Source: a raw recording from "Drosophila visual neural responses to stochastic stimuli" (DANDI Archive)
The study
The authors altered ion channel expression in single cell types of the fly motion-detection circuit to ask how the timing of excitatory and inhibitory inputs relates to speed tuning in direction-selective T4 (light-edge) and T5 (dark-edge) neurons.

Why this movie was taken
It is one of many recordings, not chosen for what it shows, and may be uneventful. By its label (T4T5_GC6f_Slo_RandomGratings) it is a genetic control: a slo overexpression transgene with no target cell type. A living female Drosophila was imaged in the optic lobe by two-photon microscopy (930 nm). T4 and T5 express GCaMP6f, brighter as calcium rises. Left: fluorescence, fixed contrast. Right: dF/F against each pixel's 25th percentile, black -31.5%, white +256.4%. The session included random gratings; stimuli and their times in this clip are not stored. Clip 0 to 59.69 s, 195 frames, each averaging 4 raw frames (about 0.31 s at the stated 13 Hz; the series header says 3 Hz, taken as an error). Only raw frames 1-780 of 12762 are included. Stored frames appear motion-corrected, so black margins and jumps can occur; 1 px smoothing; no bleaching correction. Horizontal stripes or uniform flicker are probably stray stimulus light. Scale not recorded; orientation may be rotated or mirrored.

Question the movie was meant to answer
Does T4/T5 calcium fluorescence change during this part of the session, and if so where and when?

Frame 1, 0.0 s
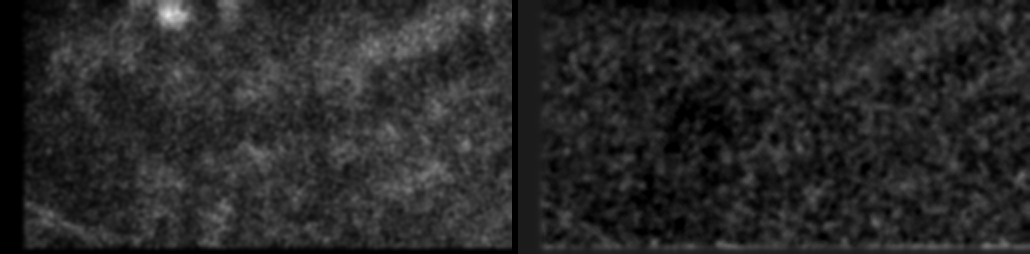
T4 and T5 neurons compute the direction of visual motion in the fly's optic lobe. In other work, T4 dendrites in the medulla and T5 dendrites in the lobula compare excitatory and inhibitory inputs from neighbouring points in space that arrive with different delays. Motion in the preferred direction depolarises the cell and opens voltage-gated calcium channels, and four directional subtypes send their axons to separate layers of the lobula plate. GCaMP6f reports the resulting calcium, lagging by a fraction of a second. Slo is a calcium-activated potassium channel that speeds repolarisation, but with no driver for the transgene this control fly should have near-normal timing. Random gratings would test which cells respond, and when.

At the start the population looks quiet. GCaMP6f gives a dim, patchy glow, as expected of densely packed fine neurites at low resting calcium, with faint oblique bands that are probably neuropil layers or axon tracts. The dF/F map is fine grain near baseline, with no layer or cluster of terminals standing out, even in the close-up. One compact structure at the tissue edge is much brighter but is not raised in dF/F, so it probably reflects dense indicator, perhaps a cell body or neurite bundle, rather than a response.

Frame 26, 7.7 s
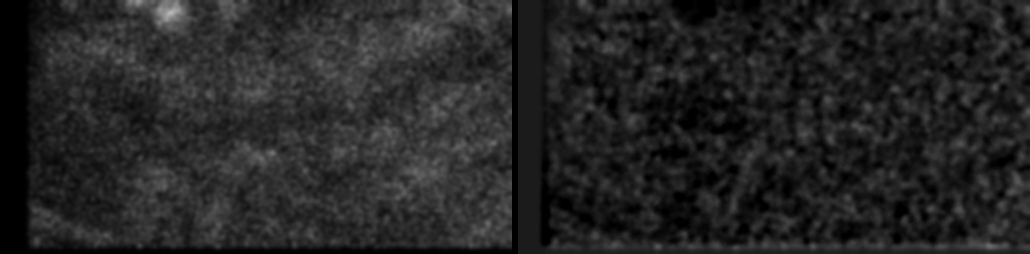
T4 and T5 neurites in the oblique band respond once, briefly, before the population settles to rest. At 0.3 s the band brightens along much of its length by roughly 50% dF/F, and a spot at its outer end, where it leaves the imaged area, rises above 200%. Only the end spot is still strong at 0.6 s, and both are near baseline by about 1.2 s. The compact structure and the other bands hold their places, so this is local calcium entry rather than movement. In other work, neighbouring terminals within one lobula plate layer respond together to motion in their preferred direction (PMC5047565), which could explain a whole strip lighting at once, but layer identity is unknown here. The response starts almost with the recording, so its trigger is not visible.

From about 1.2 to 7.7 s the dF/F map is fine grain that reshuffles from moment to moment, and no other group brightens. The compact structure dims near 4.9 s and again at 7.7 s, with a dark dF/F patch at its position, while the bands blur and a faint oblique streak appears elsewhere. These come together, so they probably reflect brain movement rather than a fall in calcium.

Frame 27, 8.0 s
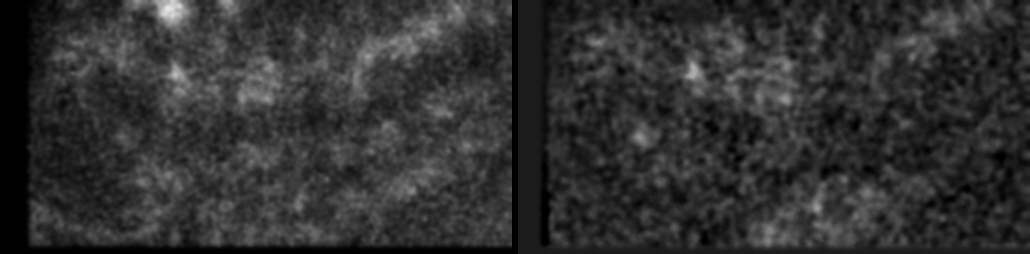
Several T4/T5 groups begin to raise calcium almost together. Within about 0.3 s, dF/F rises in separate patches: a small spot and adjoining cluster below the compact bright structure, part of the oblique band, and a broad area near the opposite edge. Tissue between them stays near baseline, so this is not uniform stimulus light. Local depolarisation opening calcium channels could do this, and GCaMP6f can brighten that fast.

The compact structure recovers its brightness and the blurred bands sharpen in the same step, as expected if the brain settles back after the movement at 7.7 s. Refocusing alone is a poor explanation, though, because at 7.4 s, just before that movement, the tissue was equally sharp and these patches were at baseline. Calcium entry is therefore more likely, although movement may alter the apparent size of the rise. One frame cannot show its decay, nor link it to a grating.

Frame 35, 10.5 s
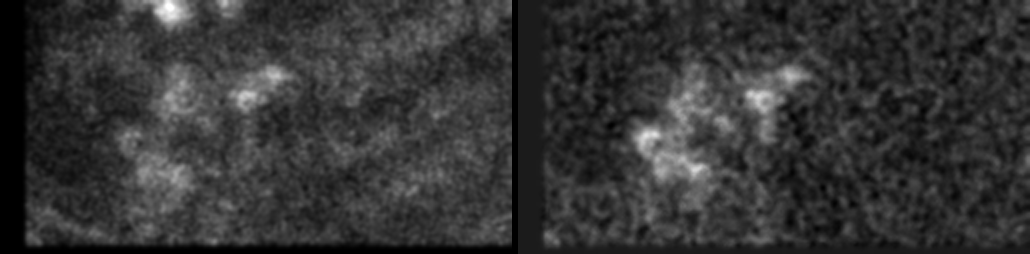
T4/T5 neurites now show clear calcium responses, with two groups active in turn. At 8.3 s the oblique band flares along its length, together with a separate patch on the far side of the darker tissue. Both have largely faded by 8.9 s and the band is near baseline by about 9.5 s, so calcium entry there was brief and GCaMP6f followed its clearance.

As the band fades, a second group below the compact bright structure rises, faintly at 8.9 s and then progressively to 10.5 s, joined from 9.5 s by a neighbouring cluster. The compact structure stays nearly steady throughout, so movement is not the cause.

This handover suggests that excitation reached different cells at different times. They may be different directional subtypes, or cells viewing different points as a pattern moved or changed; without stimulus times or layer identity, the movie cannot say which.

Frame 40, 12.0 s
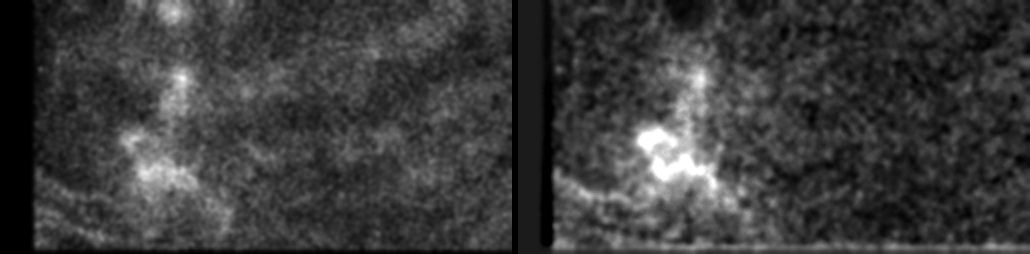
A wave of calcium enters T4/T5 neurites from the imaged tissue's near margin and reaches the hook-shaped group. From 10.5 to 11.1 s the two active clusters hold their places, both strongest at about 10.8 s. At 11.4 s a new group lights up between the hook and the near margin. At 11.7 s the strongest activity lies between that group and the hook, and at 12.0 s the hook itself reaches the top of the dF/F range, with a strand running from it toward the compact structure. The neighbouring cluster meanwhile fades to less than half its 10.8 s level. The hook's shape matches that at 10.8 s, so the same neurites are probably driven again, on top of calcium not yet cleared. Cells excited in spatial order are what an edge or grating moving across a retinotopic neuropil could produce.

The tissue also moves: the bands blur and the compact structure dims with a dark dF/F patch, as at 7.7 s. The landmarks shift by only a few per cent of the distance the activity travels, so sideways movement cannot create the order. A depth change could still inflate the hook's rise and account for part of the neighbour's loss.

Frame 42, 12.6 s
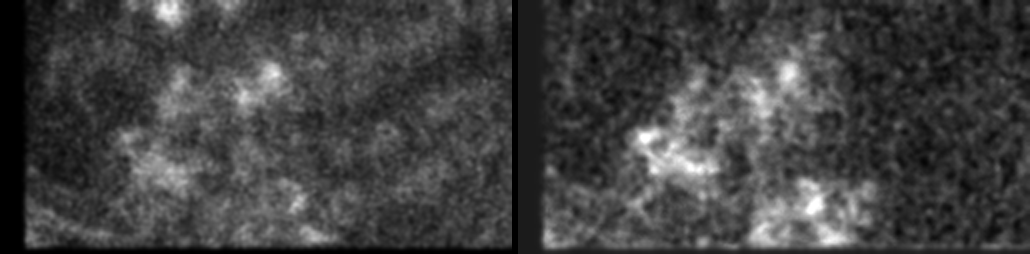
The T4/T5 calcium wave passes the hook-shaped group and travels on, away from the imaged tissue's near margin. At 12.3 s two groups rise: a cluster near the lower tissue edge that was near baseline, and a pair of spots that is the neighbouring cluster of 10.5 s, active again in the same place. By 12.6 s the stronger of the paired spots is the one farther from the hook, the lower cluster's peak has also moved farther away, and a small patch beyond it begins to rise. The hook fades by about a quarter but holds its shape, as expected if calcium entry has slowed and clearance is taking over.

The compact structure regains its brightness by 12.6 s, so refocusing could help the paired spots return. But the hook and strand stay almost in place while the peaks shift away from them, which favours successive excitation of cells. In the retinotopic optic lobe (PMC5582866), a pattern crossing the visual field could do this. Other control flies recorded with the same label type show activity crossing the neuropil one way at the same point in the session, which supports a shared visual stimulus over spontaneous activity, though its form is not stored.

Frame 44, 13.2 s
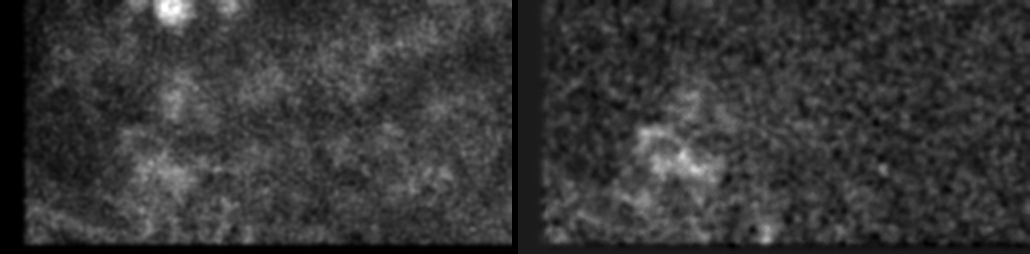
The latest T4/T5 activity ends quickly, while the hook-shaped group declines more slowly. From 12.6 to 12.9 s the paired spots and the lower cluster each lose about half of their dF/F, and by 13.2 s they are approaching baseline. The small patch on the lower cluster's far side keeps its 12.6 s level at 12.9 s and drops only then, so the last cells excited are those farthest along the wave's path. By 13.2 s little more than a spot at the tissue edge remains there. The hook is still bright at 12.9 s and clearly weaker at 13.2 s, in the same shape and place.

Calcium entry into the newer groups was therefore probably brief, followed by fast clearance. The hook shares their indicator, so its longer signal suggests a larger calcium load or some continuing input.

The compact structure stays bright throughout, which argues against loss of focus as the cause of these falls.

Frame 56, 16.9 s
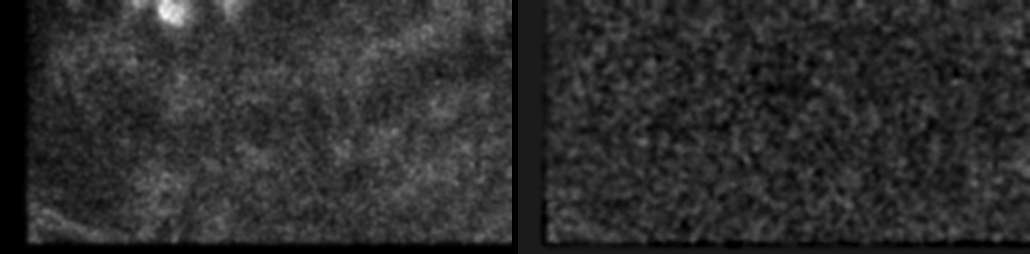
T4/T5 neurites return to resting calcium, and the whole bout of activity that began near 8 s is over. The hook-shaped group loses about a third of its dF/F between 13.2 and 13.8 s, is down to a faint trace by 14.5 and 15.1 s, and shows nothing clear above the noise by 16.3 s. Its fall since 12.0 s is close to a single exponential with a time constant of 1 to 1.5 s. A smooth decay like this fits calcium entry that has largely stopped while pumps, and probably mitochondria, clear the remainder and GCaMP6f releases its bound calcium.

The hook fades roughly in place while the compact structure stays bright and the neuropil bands remain visible. Loss of focus is therefore unlikely, and the gradual decay strengthens the case that the hook was a real response, though not the size of its 12.0 s peak.

No other group takes over, so effective excitation of these cells probably ended. That could be the end of a grating presentation or a change in its motion, but without stimulus times this is a guess.

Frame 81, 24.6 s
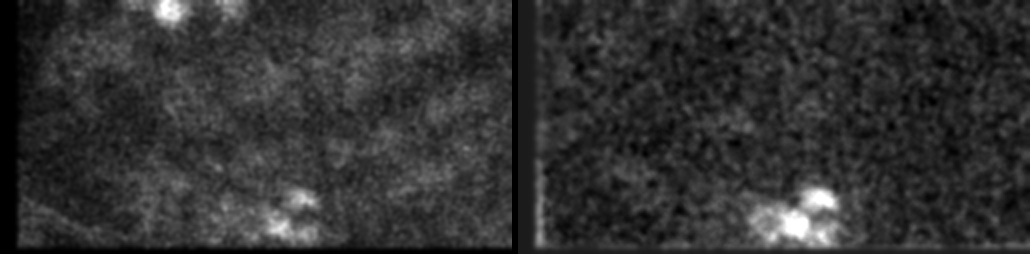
T4/T5 neurites carry a second wave of activity, again moving away from the imaged tissue's near margin, after more than 5 s near resting calcium. No group stands out through 23.1 s; the faint signals at 17.2-18.2 s coincide with dimming of the compact structure, so they are probably movement. At 23.4 s two small groups beside the near margin raise dF/F. At 23.7 s they give way to a patch farther in, which broadens below the hook's position at 24.0 s. At 24.3 s the peak has moved on toward the lower tissue edge, and by 24.6 s a group at that edge saturates the dF/F scale, with several bright lobes and a weaker flank.

The compact structure stays bright and the tissue landmarks hold their places, so local calcium entry, not movement, makes this path. The separate lobes could be neighbouring terminals or branches depolarised together, and the group may extend beyond the imaged area.

The order and direction resemble the wave of 11.4-12.9 s, although here the response stays weak until the edge. Neighbouring cells excited one after another along a retinotopic map would fit a pattern crossing the visual field in the same direction again.

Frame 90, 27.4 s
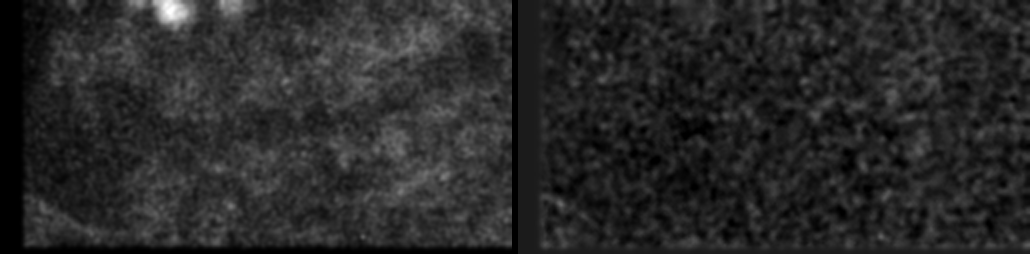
T4/T5 neurites in the lower-edge group end their response quickly, and the population returns to near resting calcium. The lobes are at the top of the dF/F range at 24.6 s, have lost about half of it by 24.9 s, when the strongest remaining signal lies slightly farther along the wave's path, and leave only a faint trace at 25.2 s. By 25.5 s they are hardly distinguishable from noise. Calcium entry was therefore probably brief, with clearance taking over once the cells repolarised. The fall has a time constant of about 0.4 s, against more than 1 s for the hook-shaped group, so this group probably carried a smaller calcium load or lost its input more sharply.

The compact structure stays bright and the upper lobe lay too far inside the edge to be lost to the slight tissue shifts, so the fall is real.

Weak spots at 25.8 and 26.5 s barely exceed the noise, so they are not clear recruitment. The second bout has paused or ended by 27.4 s; its cause remains unknown.

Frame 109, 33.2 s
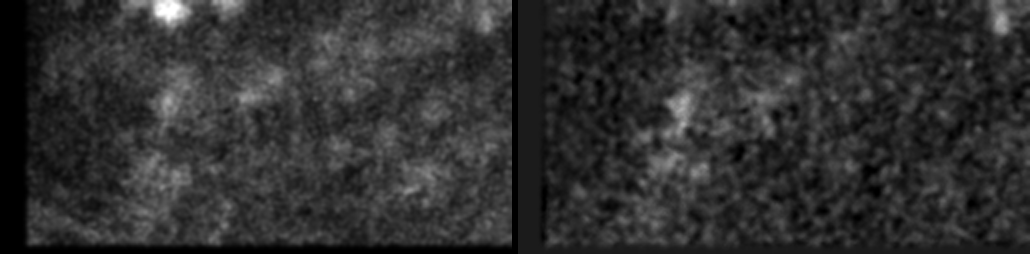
T4/T5 neurites below the compact bright structure have two modest calcium rises, suggesting that effective input to this region returns. From a quiet start at 27.4 s, they rise from 28.0 s to a bent cluster that is strongest at 28.6 s, then weaken through 29.2 s to a faint trace at 30.2 s. Across the neuropil a separate spot appears at 28.3 s, grows into a two-part patch at 28.9 s and has largely gone by 29.2 s, so distant cells are active together. By 33.2 s calcium is up again below the structure, with a weaker neighbouring patch and a compact spot at the outer end of the oblique band, the place that responded at 0.3 s.

At 31.1-31.4 s the structure nearly disappears as an oblique dF/F band appears and the whole tissue is displaced, so that change is probably movement. The structure is bright again by 32.3 s, before the clear rise at 33.2 s, which favours renewed calcium entry over simple refocusing.

Both rises are weaker than the first bout's peaks. The same cells may be re-excited by a changing stimulus, but their identity and the stimulus times are unknown.

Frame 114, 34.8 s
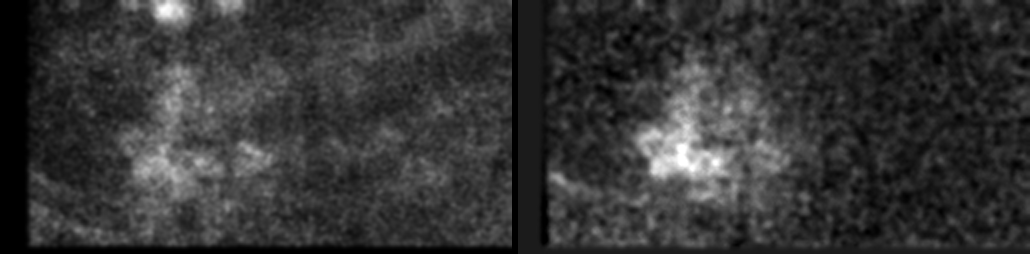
T4/T5 neurites produce the strongest activity of this bout, and it passes from group to group toward the cluster below the compact structure. That cluster holds only modestly raised calcium from 33.2 to 34.2 s. At 34.2 s a broad patch deeper in the neuropil rises. By 34.5 s the peak is an intense spot closer to the cluster, and by 34.8 s that spot has lost about half its dF/F while the cluster itself brightens strongly, mainly in its lower part.

The compact structure stays bright and the tissue landmarks hold still throughout, so these rises and the spot's fall are real changes in calcium. A thin line running parallel to the permanent near-margin streak also appears at 34.8 s; the streak keeps its place beside it, so this is probably a second neurite becoming active.

In a retinotopic neuropil, this sequence could reflect a pattern crossing the visual field. It runs toward the near margin, opposite to the waves of 11.4-12.9 and 23.4-24.6 s, as a stimulus that reverses direction might produce. That cause is a guess, because stimulus times are not stored.

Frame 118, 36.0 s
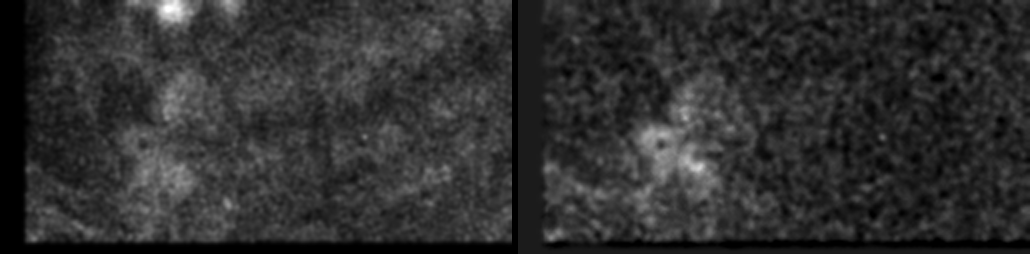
T4/T5 neurites in the cluster below the compact structure reach their strongest calcium signal of this bout, then clear more than half of it within a second. Most of the cluster saturates the dF/F scale at 35.1 s. It then breaks into separate lobes and a thinning hook, leaving a modest residue at 36.0 s. The patch deeper in the neuropil is already fading at 35.1 s. On the cluster's near-margin side a much weaker rise peaks at about 35.4 s, so the wave probably runs a little farther before it ends. Calcium entry into the cluster peaked near 35.1 s and then fell, with clearance dominating as the cells repolarised.

The lobes hold their places and the compact structure stays bright, so this is a real response. The hook closely matches the first bout's in shape and place, so the same neurites are probably excited again, although the two waves run in opposite directions. A fainter patch between the cluster and the structure fades more slowly.

The thin line beside the near-margin streak lengthens toward the cluster at 35.1 s and then weakens. The streak itself stays put, so the line is probably an active neurite.

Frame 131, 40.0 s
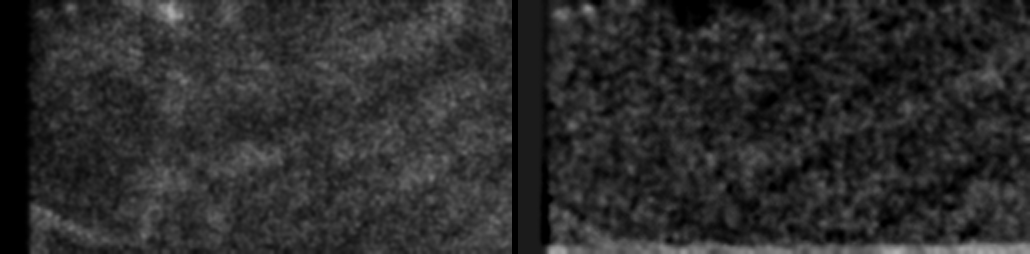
T4/T5 neurites in the cluster below the compact structure finish clearing their calcium, ending the second bout. After the steep fall before 36.0 s, the remaining signal declines more slowly: still clear at 36.6 s, faint and patchy at 37.2 s, barely above noise at 38.2 s and gone by 38.8 s. The compact structure stays bright through 39.4 s, so this is real decay rather than lost focus. The time constant is a little over 1 s, like the hook's decline in the first bout, and fits repolarised cells pumping out residual calcium, though weak continuing input could prolong it.

No other group is recruited, so effective excitation has probably stopped; whether a grating ended is unknown.

At 40.0 s the compact structure dims with a dark dF/F patch as the tissue shifts, so the bright lower edge is probably movement, not activity. The near-margin streak remains visible in fluorescence, while the thin line that ran beside it at 35 s is gone. They are therefore probably different neurites, and only the line became active.

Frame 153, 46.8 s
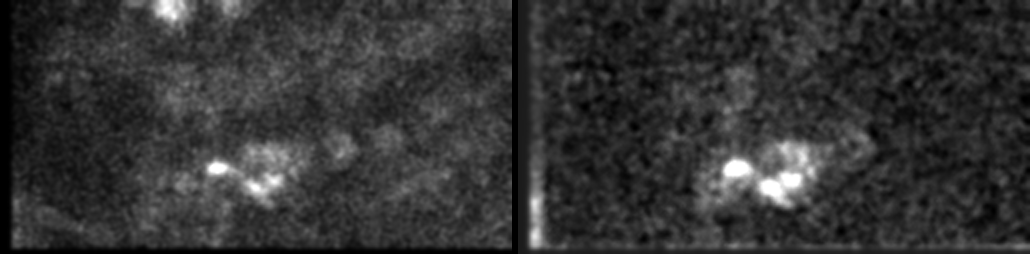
T4/T5 neurites carry a new wave of activity after more than 6 s near resting calcium. From 41.2 to 46.2 s no group stands out; a faint patch at 44.6 s is gone by 45.5 s. At 46.5 s a small ring-shaped group deep in the neuropil and an adjoining patch rise strongly. By 46.8 s the ring has lost more than half its dF/F, and the peak has moved toward the imaged tissue's near margin: one compact spot and a neighbouring pair of lobes saturate the dF/F scale, beside a more diffuse patch. The same lobes are bright in raw fluorescence while the compact structure and neuropil bands hold steady, so this is strong calcium entry, not refocusing.

The first group rises within one 0.3 s step, which suggests abrupt depolarisation opening voltage-gated channels. The ring and lobes could be terminals or branch points of a few strongly driven cells, and the diffuse patch finer neurites. The wave of 34.2-35.1 s crossed the same region in the same direction, but the active shapes differ, so the cells are probably only partly the same. Recurring motion could do this; stimulus times are missing.

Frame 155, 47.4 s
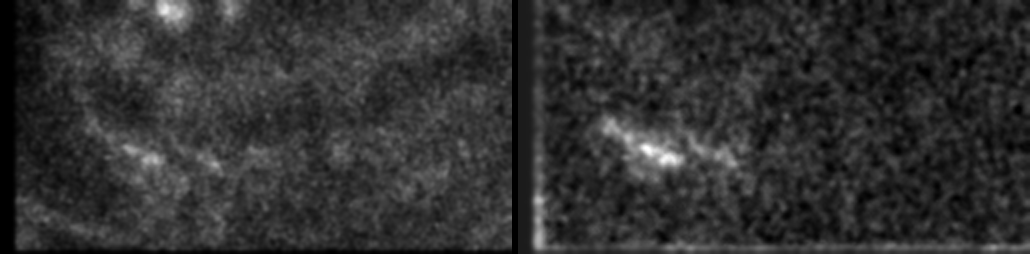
T4/T5 activity passes from the lobes below the compact structure to neurites nearer the imaged tissue's near margin within about 0.6 s. The paired lobes lose about half their dF/F by 47.1 s and the compact spot shrinks, while calcium rises diffusely on their near-margin side. By 47.4 s the lobes are close to baseline and the peak lies in an oblique strand nearer that margin, bright in raw fluorescence too, with a weaker parallel strand near the old spot.

The tissue landmarks shift far less than the activity does, so sideways movement cannot explain the handover, and the compact structure dims only slightly, so a depth change can have contributed little.

The lobes' cells have probably repolarised as their neighbours were excited. Together with the ring of 46.5 s this makes one continuous path toward the near margin, repeating the direction of 34.2-35.1 s, as a pattern crossing a retinotopic map might produce; the stimulus direction is unknown. The strand could be a row of terminals or a neurite bundle.

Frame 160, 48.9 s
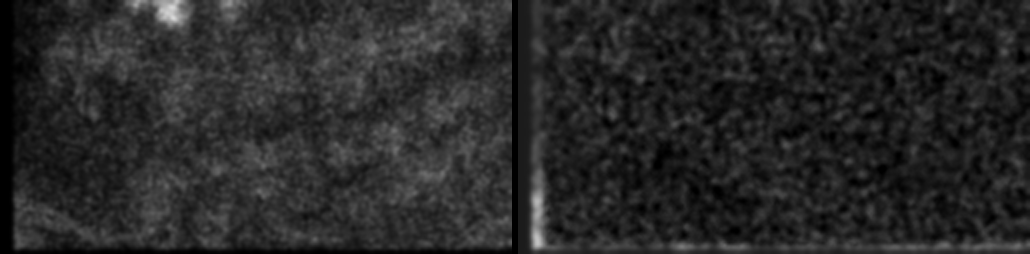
T4/T5 neurites in the oblique strand lose their calcium signal almost as fast as they gained it, and the population returns to near resting calcium. The strand reaches the upper part of the dF/F range at 47.4 s, keeps less than half of that at 47.7 s in the same place, and is hard to tell from noise by 48.3 s. Calcium entry was therefore probably a short burst, ended as the cells repolarised and clearance took over. The time constant is about 0.4 s, as for the lower-edge group at 24.6 s, and no slow tail like the hook's appears, which suggests a smaller load or no continuing input.

A faint patch still nearer the near margin is visible at 47.7 s, so the wave may run slightly farther before it dies out. The thin dF/F line at 48.0 s follows the near-margin streak itself and is probably slight movement. The compact structure stays bright, arguing against gross focus loss.

No new group follows. The second bout also fell quiet before resuming, so this may be only a pause.

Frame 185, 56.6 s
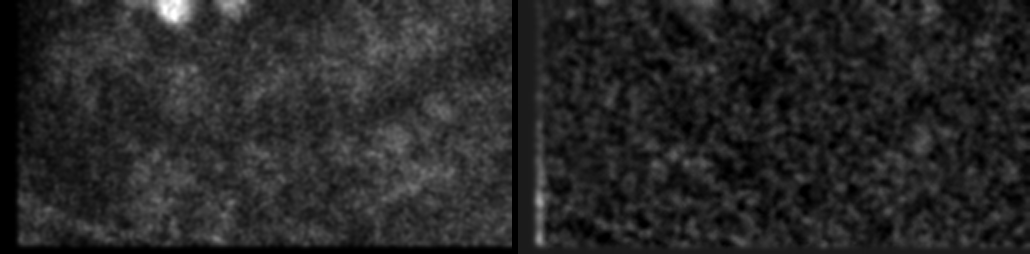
T4/T5 neurites stay close to resting calcium for most of these 7.7 s, with only weak, local activity, so the strong activity of the third bout has probably ended.

The clearest exception is a small group in the oblique band, near the same tissue edge as the compact structure but well away from it. Its calcium rises faintly at 50.2 s, is strongest at about 51.4 s, where the spot is also bright in raw fluorescence, and flickers weakly to 54.5 s before vanishing by 55.1 s. A second small spot across the darker tissue builds to a low plateau at 52.0-52.6 s and fades gradually over the next two seconds. The cluster below the compact structure also has a brief, weak rise at 52.6 s. A few cells receiving weak or poorly matched input, or spontaneous activity, could produce such signals.

The compact structure stays bright and itself gains slight dF/F from about 51 to 54 s, so a small depth change may add to the weaker signals. It explains the first spot poorly, because that spot brightens before the structure does and its flicker does not follow it.

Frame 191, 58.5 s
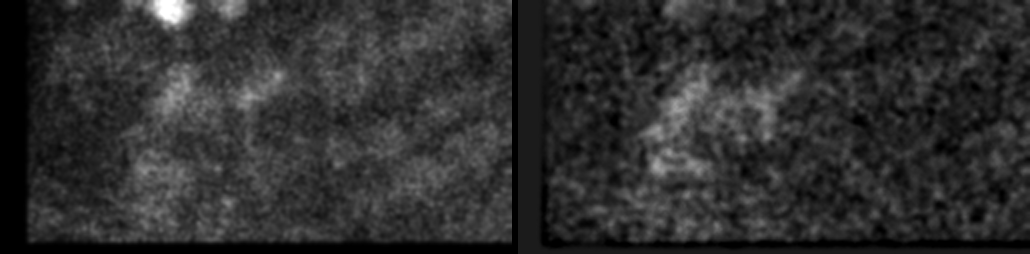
T4/T5 neurites below the compact structure begin another calcium rise, weaker and slower than earlier ones. Faint patches appear there within one step at 56.9 s, a neighbouring group deeper in the neuropil joins by about 57.5 s, and by 58.5 s dF/F outlines an oblique strip, a short lower bar and a dimmer branch beside them. Signal builds over about 1.5 s without approaching the earlier saturation, and no clear handover occurs. Weak input shared by several neighbours could let calcium accumulate this way, whereas the 46.5 s rise was more abrupt.

Movement may contribute, because the tissue drifts over the same interval and the compact structure gains slight dF/F; a small depth change could bring brighter neurites into focus. However, the strip and the branch also brighten in raw fluorescence, the branch has the same shape as the neighbouring cluster at 10.8 s, and other control flies recorded this way also have T4/T5 activity close to this point in the session. A real, modest response is therefore more likely. Brief brightening of the far oblique bands at 56.9 s does not persist and is probably movement.

